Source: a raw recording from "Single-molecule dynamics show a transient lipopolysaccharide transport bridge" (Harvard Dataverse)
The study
The authors film single dye-labelled subunits (LptA, B, C, D or E) of the machine that carries LPS from the inner to the outer membrane, in bacteria inferred to be live Escherichia coli. Conditions include arabinose induction of LptC variants and LpxC inhibition, with controls.

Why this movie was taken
One of many recordings at 0.1 s per frame for tracking spots. Cells carry arabinose-inducible LptC(G153R), a mutant with disrupted LptA binding; this is the uninduced control (inferred from the file name). Yellow to white: labelled LptA (tag and dye unknown), by TIRF, lighting only the cell side next to the coverslip. Blue: cell bodies from one inverted phase-contrast still taken about 57 s earlier, repeated in every frame, so it cannot show change and may be offset. No stimulus recorded. 150 frames, 0 to 15.2 s, the start of a 41 s recording; 30.7 µm crop, 0.080 µm per pixel, smoothed, background subtracted, fixed contrast, no bleach or drift correction. Brightness and spot counts cannot be compared between movies. Spots may vanish by bleaching, blinking or leaving the lit zone; some may be dye on the glass.

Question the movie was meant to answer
How do individual LptA spots behave over time in cells where the mutant LptC is not induced?

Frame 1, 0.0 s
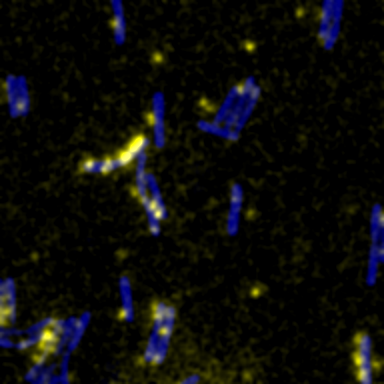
These rod-shaped cells, inferred to be E. coli, must keep supplying LPS to the outer leaflet of their outer membrane. From other work, LptB2FG uses ATP to extract LPS from the inner membrane and passes it to LptC. Periplasmic LptA then bridges LptC to the LptD/LptE translocon, so LPS can slide across the aqueous gap in a shielded groove. Here labelled LptA tests how long that bridge lasts: LptA held at both membranes should stay nearly still, whereas free periplasmic LptA should diffuse fast enough to blur within 0.1 s. With LptC(G153R) uninduced, docking presumably relies on normal LptC.

At the start, most cells show no spots or only a few compact ones, as expected if only a small share of LptA carries visible dye. Compact spots fit slow or anchored molecules, but one frame cannot show mobility. One bent cell, or end-to-end pair, carries far more label, concentrated along one half; uneven labelling or a damaged envelope could explain it, so it is a poor guide to single bridges. Several spots sit just beside cells on the same side, probably because the earlier cell image is offset, while isolated ones far from any cell are probably dye on the glass.

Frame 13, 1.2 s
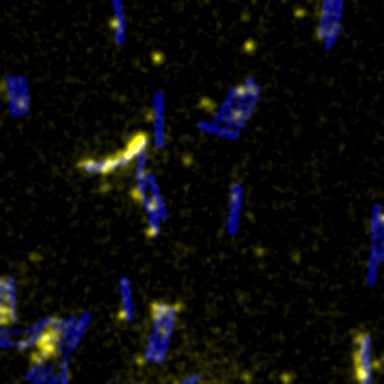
Some labelled LptA is being held in place for more than a second, as expected if it is docked in bridges between the two membranes. A spot at one pole of a short, isolated cell dims and recovers without clearly leaving its site, and another stays put in the overlapping cell pair below the bent cell. Free periplasmic LptA would probably cross much of a cell in that time. Still, docking is an inference, because LPS transport is not seen and dye stuck beneath a cell would look just as still.

Other spots are short-lived. One midway along a side-by-side pair fades after about 0.4 s, while another appears at that pair's end by 0.8 s. Release of LptA could explain the loss, but a spot far from any cell also fades by about 1 s, so bleaching or blinking is equally plausible. The bent cell's label shifts between patches and smears, too crowded to follow single molecules.

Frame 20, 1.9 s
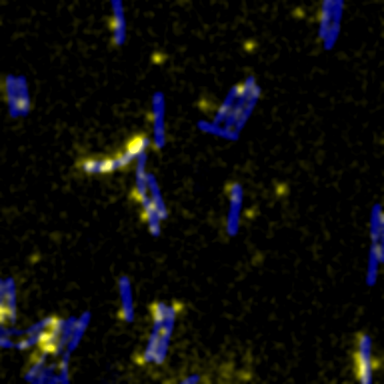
Some LptA stays put while label elsewhere in the same cells disappears, as expected if individual bridges have different lifetimes. In the side-by-side group with a cell lying across its end, a spot near the opposite end holds its place throughout, while one midway along fades over the first few tenths of a second. The spot at the short isolated cell's pole also persists, now for nearly 2 s.

In the overlapping pair, the lower-pole spot weakens by 1.6 s as a neighbouring site briefly brightens, and by 1.9 s its signal is split between fainter spots. LptA could be diffusing between docking sites, but several molecules blinking independently would look the same. A spot appearing away from any cell at 1.3 s and lasting to 1.9 s, probably on the glass, shows that long dwell alone does not prove docking.

The bent cell's densest label shrinks from a streak to a compact patch, probably through bleaching or redistribution.

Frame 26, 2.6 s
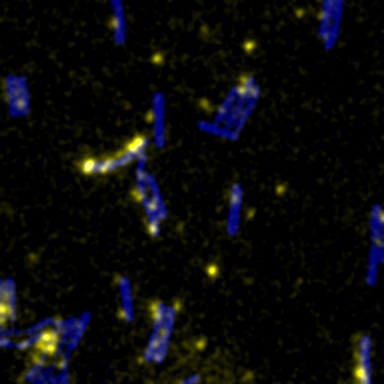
LptA is being lost from some sites and held at others, consistent with bridges that differ in lifetime. In the lone short cell beside the overlapping pair, the signal at one pole brightens until 2.3 s, then is nearly gone by 2.6 s. Another lone cell, near the lower side-by-side pair, keeps its polar spot throughout and gains a fainter one at the opposite pole from 2.4 s. Release and rebinding could do this, but so could bleaching and blinking. A bright spot away from any cell appears within one frame at 2.6 s, probably dye landing or switching on at the glass.

In the overlapping pair, LptA signal returns to the lower pole by 2.6 s while an upper side site persists, which weakens a simple release-and-leave reading.

In the bent cell, the middle patch fades after 2.1 s as the far tip brightens. Mobile LptA may be redistributing about 1.4 µm along the envelope, though independent blinking remains possible.

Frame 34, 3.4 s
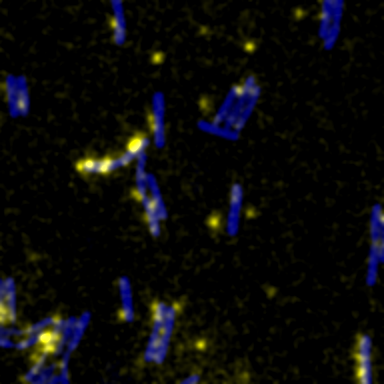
Labelled LptA remains held at some sites while its signal is lost from neighbouring ones, still consistent with bridges of unequal lifetime. In the overlapping pair, the upper side site and a mid-cell site persist for the whole interval. The lower-pole signal weakens unevenly, and by 3.3 s a brief spot lights up just beside it. That could be LptA moving a short way and redocking, or a second molecule blinking on.

The lone cell near the lower side-by-side pair keeps one polar spot, but its fainter opposite-pole spot is gone by 2.7 s, so that stay lasted only a few tenths of a second.

Label away from cells limits what these losses mean: the bright spot that appeared at 2.6 s dims at 3.1 s and is gone by 3.3 s. Dye probably on the glass can therefore mimic a short-lived bridge.

In the bent cell, the tip patch stretches and resolves into two foci from about 3.0 s, while the dense opposite end stays put. Local LptA movement or independent blinking could both explain this.

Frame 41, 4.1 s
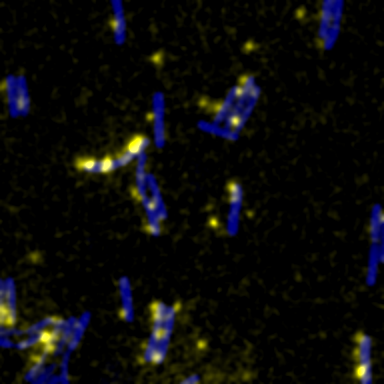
LptA appears to be alternating between mobile and held states. In the side-by-side group with a cell lying across its end, label lights two sites about 1.3 µm apart at 3.6 s, concentrates at the site beside the crosswise cell through 3.9 s, then shifts to the site farther along the group by 4.0 s and stays there at 4.1 s. One LptA could be leaving one holding site, diffusing through the periplasm within a frame and being captured at another. Because both sites were lit together at 3.6 s, two molecules blinking alternately would also fit.

In the overlapping pair, the upper side and mid-cell sites persist despite flicker, favouring stable holding there, though this could also include dye on the glass. New label appears at one pole of the lone cell beside that pair at 4.0 s and brightens by 4.1 s, probably through capture or unblinking.

In the bent cell, the two tip foci merge into one compact patch by 3.6 s, then spread again. LptA may be moving locally there, but one focus going dark and relighting would look the same, so this does not show whether either was a bridge.

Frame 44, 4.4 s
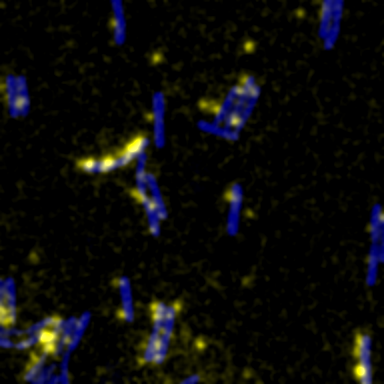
Labelled LptA stays held at several sites while other label moves slowly along one cell. In the lone cell beside the overlapping pair, the label that lit the tip at 4.1 s lies about 0.5 µm farther in by 4.2 to 4.3 s, and is still there, dimmer, at 4.4 s. It now sits near a fainter spot that has stood in this cell from the start. Free periplasmic LptA would probably blur over more of the cell, so this LptA may still be attached to something slower, perhaps a partner in one membrane; a second dye lighting as the first darkened would also fit.

In the overlapping pair, the upper side and mid-cell sites persist, and the lower-pole label flickers, weak at 4.2 s and stronger at 4.3 s, without going out. In the lone cell near the lower side-by-side pair, faint label returns at the opposite pole at 4.4 s, perhaps through rebinding or recovery from a dark state.

A bright spot outside the cells, probably on glass, vanishes between 4.3 and 4.4 s. Such abrupt loss fits single-dye bleaching or blinking, and shows that disappearance need not mean bridge release.

In the group with the crosswise cell, the farther site stays lit and the site beside the crosswise cell stays dark, as a hop requires. Another site nearby also lit up at about 4.0 s, so separate molecules remain possible.

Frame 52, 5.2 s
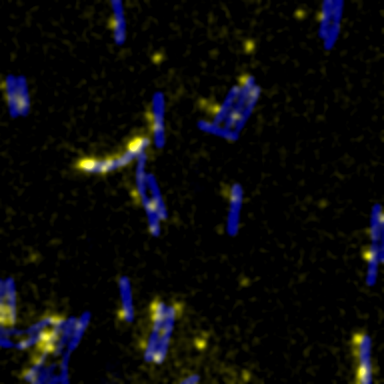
LptA keeps exchanging between held and unheld states, with many visits lasting only a few tenths of a second beside steadier sites. In the overlapping pair, label builds at the lower pole from 4.6 s, peaks at 4.9 to 5.0 s and by 5.2 s is back to the fainter spot that stays lit there. The mid-cell site persists. The upper side site keeps its main spot, but a close neighbour, about 0.6 µm away, is lost at 5.0 s. Extra LptA is probably visiting occupied places, though one blinking dye would look similar.

In the lone cell beside that pair, the label that moved in from the tip brightens near the fainter standing spot at 4.5 to 4.7 s, spreads along the cell at 4.9 s and is nearly gone by 5.2 s, leaving the standing spot. Release into faster movement fits this better than bleaching alone, but the signal is weak. In the short cell beside the bent cell, a second focus shows about 0.9 µm from the steady flank spot, first at 4.7 s and again at 5.1 to 5.2 s, so mobile and held LptA may share this cell.

In the group with the crosswise cell, the nearby site goes dark by 4.8 s and faintly returns at 5.2 s, favouring blinking or rebinding over permanent bleaching. The bent cell's label becomes concentrated at its two ends as its middle dims.

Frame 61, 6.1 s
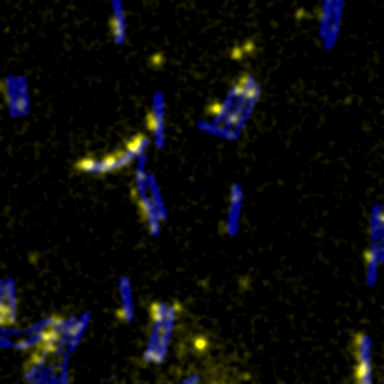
LptA is moving slowly in one cell beside LptA that stays held. In the short cell beside the bent cell, the flank spot stays put while a second label, bright about 1 µm away at 5.5 to 5.6 s, lies almost against it at 5.8 to 5.9 s, then moves off again by 6.1 s. Most of its steps are under 0.5 µm per frame. A protein carried by a single membrane helix diffuses in this range in E. coli, at about 0.4 µm²/s (PMC4276291), so this LptA may be riding on an inner-membrane partner such as LptC without being anchored at both ends; that is a guess.

Some sites held for seconds also lose label. In the overlapping pair, the mid-cell site, lit since the start, fades by 5.7 s. The upper side site dips at 5.9 to 6.1 s but stays lit, as diffuse label appears along that flank. Release into the periplasm would fit the loss, but so would bleaching.

Other visits are short. The lone cell beside that pair brightens at its pole around 5.8 s, and a spot midway along the lower side-by-side pair is bright only at 5.5 to 5.7 s. The site near the crosswise cell brightens by 5.3 s and stays lit, unevenly, so its dark period was not permanent bleaching of all label there. In the bent cell a middle patch returns at 5.7 s, while the far tip dims only briefly.

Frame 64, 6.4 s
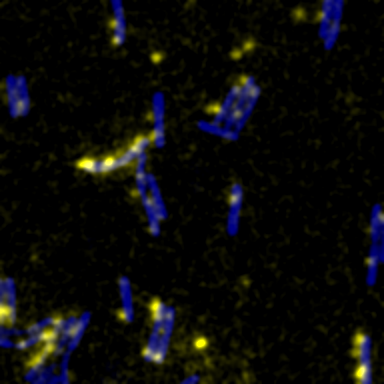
One LptA stays held in the short cell beside the bent cell while another moves away from it. The flank spot remains lit at its place throughout. The second label lies about 0.6 µm from it at 6.1 to 6.2 s, stretching the pair's combined signal, then about 1.2 µm away at 6.3 s, and by 6.4 s forms a focus about 1.6 µm away near the pole facing the bent cell. Movement over a few frames suits LptA attached to a partner in one membrane better than free periplasmic LptA, which should blur. The last signal could instead belong to the bent cell's end or to another molecule.

In the overlapping pair, the diffuse flank label is gone by 6.3 s, while the upper side site flickers but stays lit, so it has not visibly lost its LptA.

The bent cell's patch at the end nearest the short cell loosens by 6.3 s, while the middle and opposite-end patches stay compact, so its label is not uniformly mobile.

In the group with the crosswise cell, the paired foci at the opposite end, bright at 6.1 s, dim by 6.3 s, a brief flare at sites that had already been lit.

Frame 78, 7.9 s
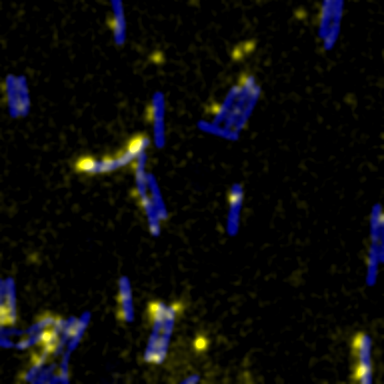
LptA settles for longer stays at some sites while others lose and regain label. The lone cell beside the overlapping pair, which earlier showed bright label at its pole only briefly, keeps a bright spot there throughout, about 1.5 s. It lies on the faint spot already standing at that site, so either a second LptA was captured there or a dark dye switched on. Brief foci near its opposite pole show at 6.9 and 7.2 s. In the short cell beside the bent cell, the steady flank spot nearly doubles in brightness from 7.5 to 7.8 s and then falls back, as if another LptA had stopped beside it.

In the overlapping pair, mid-cell label relights at 6.5 to 6.7 s, within about 0.3 µm of the earlier site, consistent with rebinding or blinking. The focus that appears at 7.0 s and stays is about 0.7 µm away on the flank, so it is a different holding site.

The lower side-by-side pair brightens at its lower end from 6.6 s and stays bright, while a spot just outside its opposite end goes dark at 6.4 s and relights in place by 6.7 s, as a blinking dye would.

In the bent cell, the middle patch dims between 7.7 and 7.9 s as the end facing the short cell brightens, roughly 2.7 µm away. That is probably too far for one LptA in 0.2 s, so independent molecules or blinking are likelier.

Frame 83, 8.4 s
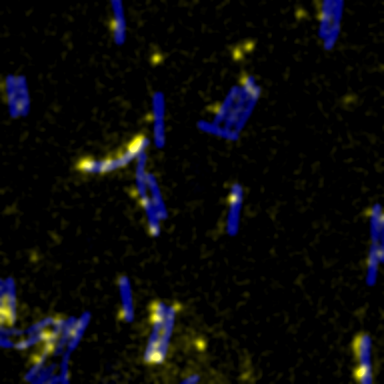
LptA visits briefly beside LptA that stays held in the lone cell near the lower side-by-side pair. Its polar spot is lit throughout, while a second label shows at mid-flank at 7.9 to 8.0 s, about 1.4 µm away, and is gone by 8.1 s. The polar spot is a little brighter at 8.1 s only, so a short capture there is possible, but a mid-flank molecule going dark or leaving the lit zone fits as well.

In the side-by-side pair, the corner spot flares at 7.9 s and falls back at 8.0 s, and a site about 0.8 µm along the same flank brightens at 8.3 s. Both places had been lit before and stay lit together, so at least two molecules are probably present, rather than one that hopped.

The lone cell beside the overlapping pair still holds LptA at its pole, now for about 2 s. The bright spot outside the cells, probably on glass, dims sharply between 8.1 and 8.2 s without moving, as when one of several dyes bleaches or goes dark, so partial signal loss at a site need not mean LptA release.

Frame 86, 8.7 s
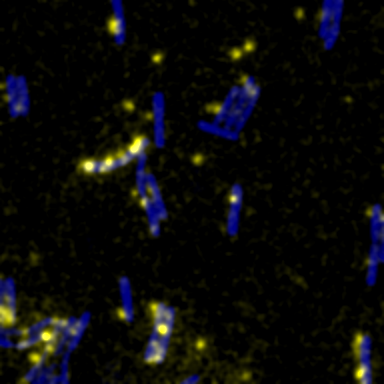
Labelled LptA in the lower side-by-side pair seems to leave one holding site as another fills. The flank site that flared at 8.3 s falls back sharply at 8.5 s, just as a focus appears about 1.2 µm away, midway along the pair, where it stays and brightens through 8.7 s. Free periplasmic LptA could plausibly cover that distance in 0.1 s and be recaptured. However, label at the pair's lower end dims in the same frame, and a spot just outside the pair's corner disappears, so the new focus has several possible sources, or could be a different molecule unblinking.

Other LptA stays held. The lone cell beside the overlapping pair keeps its polar spot, now for over 2 s, and the overlapping pair keeps its side and flank sites while its lower-pole label dims. The lone cell near the side-by-side pair also keeps one polar spot; diffuse label at its opposite pole at 8.5 s is gone by 8.7 s, suggesting LptA that was never firmly captured.

Two spots appear away from cells, at 8.6 and 8.7 s, so abrupt appearance alone does not prove docking.

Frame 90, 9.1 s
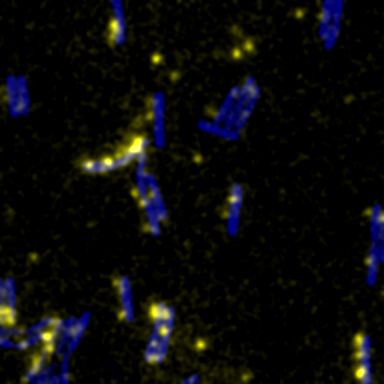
LptA stays engaged at some sites while weaker label comes and goes, still fitting bridges of unequal lifetime. The lone cell beside the overlapping pair keeps its polar spot, now for about 2.7 s, though it dims at 9.1 s as label also shows along its flank. In the overlapping pair, a focus about 1 µm from the flank site flashes at 8.8 s and has weakened by 9.1 s, while the two side and flank spots remain.

In the lower side-by-side pair, the midway focus weakens from 8.9 s but persists, and the corner site, already lit, brightens and widens at 9.1 s. With both lit, capture of another LptA or unblinking fits better than one molecule hopping. The lone cell nearby keeps its polar label with only ordinary flicker, and by 9.1 s separate label shows near its opposite pole, so held and visiting LptA are present together.

Near the bent cell, an isolated spot loosens at 8.9 s and spreads into the gap beside that cell by 9.1 s. This is probably label detaching from glass, so mobility alone does not prove periplasmic LptA.

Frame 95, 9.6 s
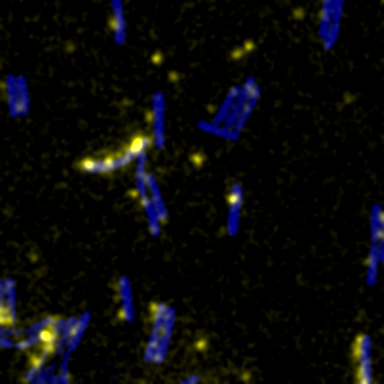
LptA seems to pass from a spread-out state to a firmly held one in the lone cell beside the overlapping pair. Label trailing along its flank at 9.1 s is gone by 9.3 s, while the polar spot becomes bright and compact and stays so to 9.6 s. Capture of mobile LptA at a site already in use would fit, as would unblinking there while another molecule fades.

Elsewhere LptA moves without changing the held spots. In the lone cell near the lower side-by-side pair, a second label drifts about 0.5 µm from near the opposite pole toward mid-cell between 9.1 and 9.5 s, then weakens, while the polar spot stays lit. Such slow drift suits LptA attached to one membrane better than free LptA. In the short cell beside the bent cell, the flank spot also stays lit, as label shows near the pole facing away from the bent cell at 9.2 s and is gone by 9.4 s.

The lower side-by-side pair loses label in steps: its midway focus drops at 9.2 s, a lower-end focus flares at 9.2 to 9.3 s then fades, and the corner weakens. Release or bleaching could explain this. Brightening of a spot away from cells by 9.3 s shows that dye fluctuations alone can mimic capture.

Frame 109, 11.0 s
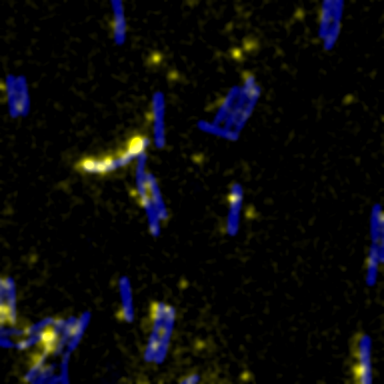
Some LptA remains firmly held while other molecules seem to gather and loosen. The lone cell beside the overlapping pair keeps its bright polar spot, now for about 4.6 s, as expected of a durable bridge, although replacement by another LptA at the same site would look the same. It is not the longest-lit site: the polar spot in the lone cell near the lower side-by-side pair and the short cell's flank spot have both stayed lit since the start, for 11 s.

In the overlapping pair, diffuse label at 10.1 s gives way to a focus by 10.3 s, about 1 µm from the steady flank site; it peaks at 10.8 to 10.9 s and then dims and spreads. Capture followed by loosening would fit, as would blinking of several molecules. The short cell's flank spot brightens at 10.2 s, and by 10.4 to 10.9 s extra label extends from it toward the pole facing away from the bent cell. The steady spot stays in place, so a second LptA probably stopped there and moved off.

The bent cell gains a focus between its far tip and middle patch at 11.0 s, while both neighbours stay lit, so fresh capture or unblinking fits better than a hop. A spot away from cells dims at 9.8 s and recovers in place by 10.1 s, so blinking alone can mimic rebinding.

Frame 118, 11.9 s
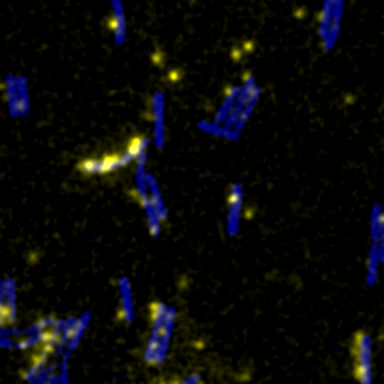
LptA in the short cell beside the bent cell stays held on the flank while another LptA visits one pole. Label gathers near the pole facing away from the bent cell from 11.5 s, brightens to 11.8 s about 1.4 µm from the flank spot, and is gone by 12.0 s, with only a trace at 11.9 s. The flank spot is still lit beside it at 11.8 s and dims but does not vanish at 11.9 s. Two molecules are therefore needed, and the polar one made only a short stay, ended by release, bleaching or blinking.

In the overlapping pair, the focus that formed by 10.3 s is lost between 11.7 and 11.8 s, after about 1.5 s, while the steady side, flank and lower-pole sites remain. The group with the crosswise cell gains a focus from 11.2 s that strengthens at 11.4 s and holds to 11.9 s, suggesting capture. In the lone cell near the lower side-by-side pair, the steady polar spot nearly doubles in brightness at 11.2 to 11.4 s, as if a second LptA briefly joined it.

The lone cell beside the overlapping pair still keeps LptA at its pole, now for about 5.5 s, so loss elsewhere is not uniform. Away from cells, one spot vanishes by 11.6 s and another brightens sharply at 11.8 s, so dye switching remains a rival explanation.

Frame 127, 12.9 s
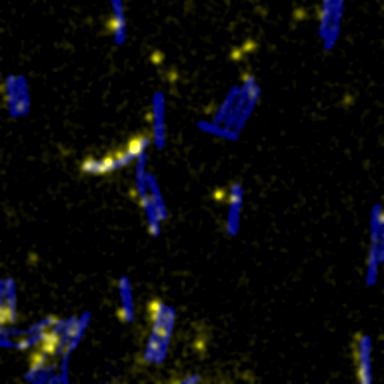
The long bright hold in one cell now ends abruptly. The lone cell beside the overlapping pair keeps its bright polar LptA until 12.0 s, about 5.7 s in all, then drops by 12.2 s without an obvious trail to the same faint spot that stood there before the hold began. The bridge may have come apart, but bleaching would give the same sudden loss. The remaining spot suggests that a second LptA stays there. A bright spot from 12.8 s, about 1.2 µm away and outside the cell outline, came too late to be that molecule simply leaving, and is probably on the glass.

The short cell beside the bent cell keeps its flank spot, which brightens briefly at 12.1 and 12.6 s; a second LptA stopping there or dye flicker would fit.

In the lower side-by-side pair, a site toward the lower end flares at 12.2 s and fades, the midway focus is strong by 12.5 s, and the corner brightens by 12.9 s. LptA could be moving between sites, but all three were already lit, favouring several flickering molecules.

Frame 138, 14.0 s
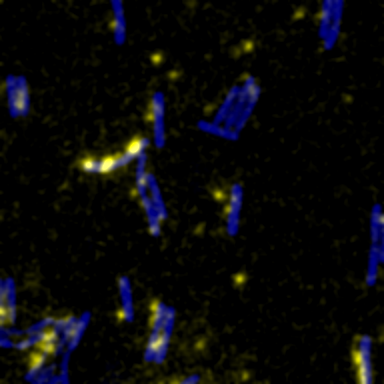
LptA in the lone cell beside the overlapping pair now makes only weak, brief visits beside one faint spot that stays lit. The faint polar spot persists after the bright hold has ended, while separate label shows about 1.8 µm away near the opposite pole at 13.1 s and is gone by 13.3 s, and a flank focus appears at 14.0 s. Mobile LptA sampling several sites would fit, as would different molecules blinking.

In the short cell beside the bent cell, the flank spot also stays lit, as a second label shows at 13.8 to 14.0 s toward the pole facing away from the bent cell. In the lower side-by-side pair, the midway focus is bright at 13.3 s and fades by 14.0 s, as a focus about 1.3 µm away toward the lower end brightens. One LptA may have changed sites, but both places were lit before, so independent flicker is as likely.

Other LptA stays held: the lone cell near that pair keeps its polar spot, and the overlapping pair its lower-pole spot. The overlapping pair also gains label at its end nearest the bent cell from 13.7 s. A spot away from cells appears by 13.6 s and stays put, so steady label still does not prove docking.

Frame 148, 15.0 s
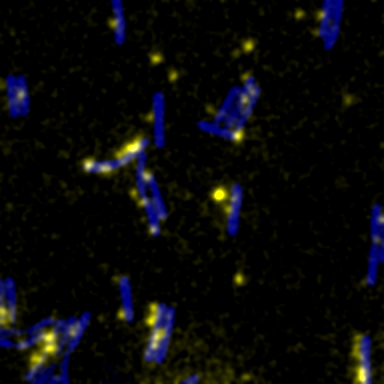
LptA in the bent cell seems to be redistributing rather than staying in fixed bridges. The middle patch breaks up at 14.2 s and is strong again at 14.3 s. It then fades as foci show between it and the end facing the short cell, at 14.4 to 14.7 s, and by 15.0 s the middle is weak while label stretches along that end. Diffusion with brief captures would fit, though crowded molecules blinking or bleaching could look the same.

In the lone cell beside the overlapping pair, label brightens at the faint polar spot at 14.3 s and by 14.8 s only the faint spot is left, another short stay. The nearby spot outside that cell brightens sharply in place at 14.9 s, so dye switching still mimics capture.

The group with the crosswise cell lights several sites by 15.0 s, too far apart for one molecule. The overlapping pair's side and lower-pole sites persist, and label at its end nearest the bent cell stays lit to 14.8 s before weakening, so LptA holding remains uneven: some sites last seconds, others fractions of one.

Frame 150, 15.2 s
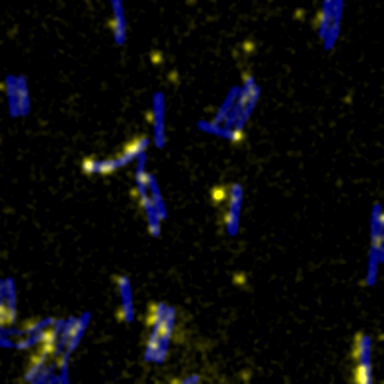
LptA in the lone cell beside the overlapping pair may be moving a short way and being caught again. A weak mid-flank focus at 15.0 s spreads along the cell at 15.1 s, and by 15.2 s it is replaced by a compact focus about 0.7 µm toward the pole opposite the faint standing spot. Free periplasmic LptA could cover that distance, but one dye darkening as another lights would look similar.

In the lower side-by-side pair, the elongated midway focus resolves into two about 1.5 µm apart, so it probably held several molecules, while the corner stays lit. The group with the crosswise cell loses most weak label within 0.1 s but keeps the site at the crosswise cell's end.

Over these 15 s, uninduced cells show LptA holds from tenths of a second to the whole recording: the polar spot in the lone cell near that pair and the short cell's flank spot never went out. Other label was gained, lost or moved beside such spots. That fits bridges that form and dissolve around some very durable ones, but bleaching, blinking and glass-bound dye prevent reading true bridge lifetimes from it.

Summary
*E. coli* must carry LPS to its outer membrane. From other work, LptB2FG extracts it using ATP and passes it to LptC, and LptA bridges the periplasm to LptD/E. Bridged LptA should stay nearly still, while free LptA should blur.

Labelled LptA behaved in three ways here. Some spots stayed lit in place for all 15.2 s, including a polar spot in the lone cell near the lower side-by-side pair, the flank spot of the short cell, and the overlapping pair's lower-pole spot. Other label came and went. In the lone cell beside the overlapping pair, bright label joined a faint standing spot from about 6.4 to 12.0 s, then was lost abruptly. The overlapping pair's mid-cell site was lit from the start and faded by 5.7 s; a flank site about 0.7 µm away lit at 7.0 s. A third kind moved slowly: in the short cell, label wandered near the flank spot from 4.7 s and reached the pole facing the bent cell by 6.4 s. The bent cell's dense label kept rearranging.

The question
Partly. In uninduced cells, LptA spots are neither uniformly fixed nor uniformly mobile: visible stays range from tenths of a second to the full 15 s. The best-followed moving label, in the short cell, gives roughly 0.3 to 0.4 µm²/s if it was one molecule. This fits bridges that form and dissolve beside durable ones, but dye switching could imitate many gains and losses. The movie cannot give bridge lifetimes, show LPS transport or reveal the mutant's effect. Spots lit for about 15 s also occur in two other uninduced recordings and one induced recording, in cells and away from them, so they alone do not mark working bridges.

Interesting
The slow label may be LptA attached at one end only, for example to LptC in the inner membrane: its speed is close to the 0.4 µm²/s measured for a protein with a single membrane helix in *E. coli* (PMC4276291). Confidence is low, from one track. Tracking LptC alongside LptA would test it. Earlier structural work also suggested that the bridge may assemble dynamically (PMC5575297).

Extra label repeatedly brightens at or beside spots that never go out, as at the lone cell's pole and the short cell's flank. LptA may dock near places already in use, but a fluctuating dye would look the same. Two-colour imaging of LptA with LptD or LptB, with blinking measured in fixed cells, would separate these.

Two spots away from cells, beyond the short cell's pole and above the group with the crosswise cell, hold steady brightness in all 150 frames, while other off-cell spots vanish within a second. If the lasting ones are single dyes, bleaching is less likely to explain every cellular loss, but they may be clusters. The bent cell holds far more label than its neighbours; it may make more LptA, take up more dye or have a damaged envelope. Bleaching-step counts and a membrane-integrity dye would help.

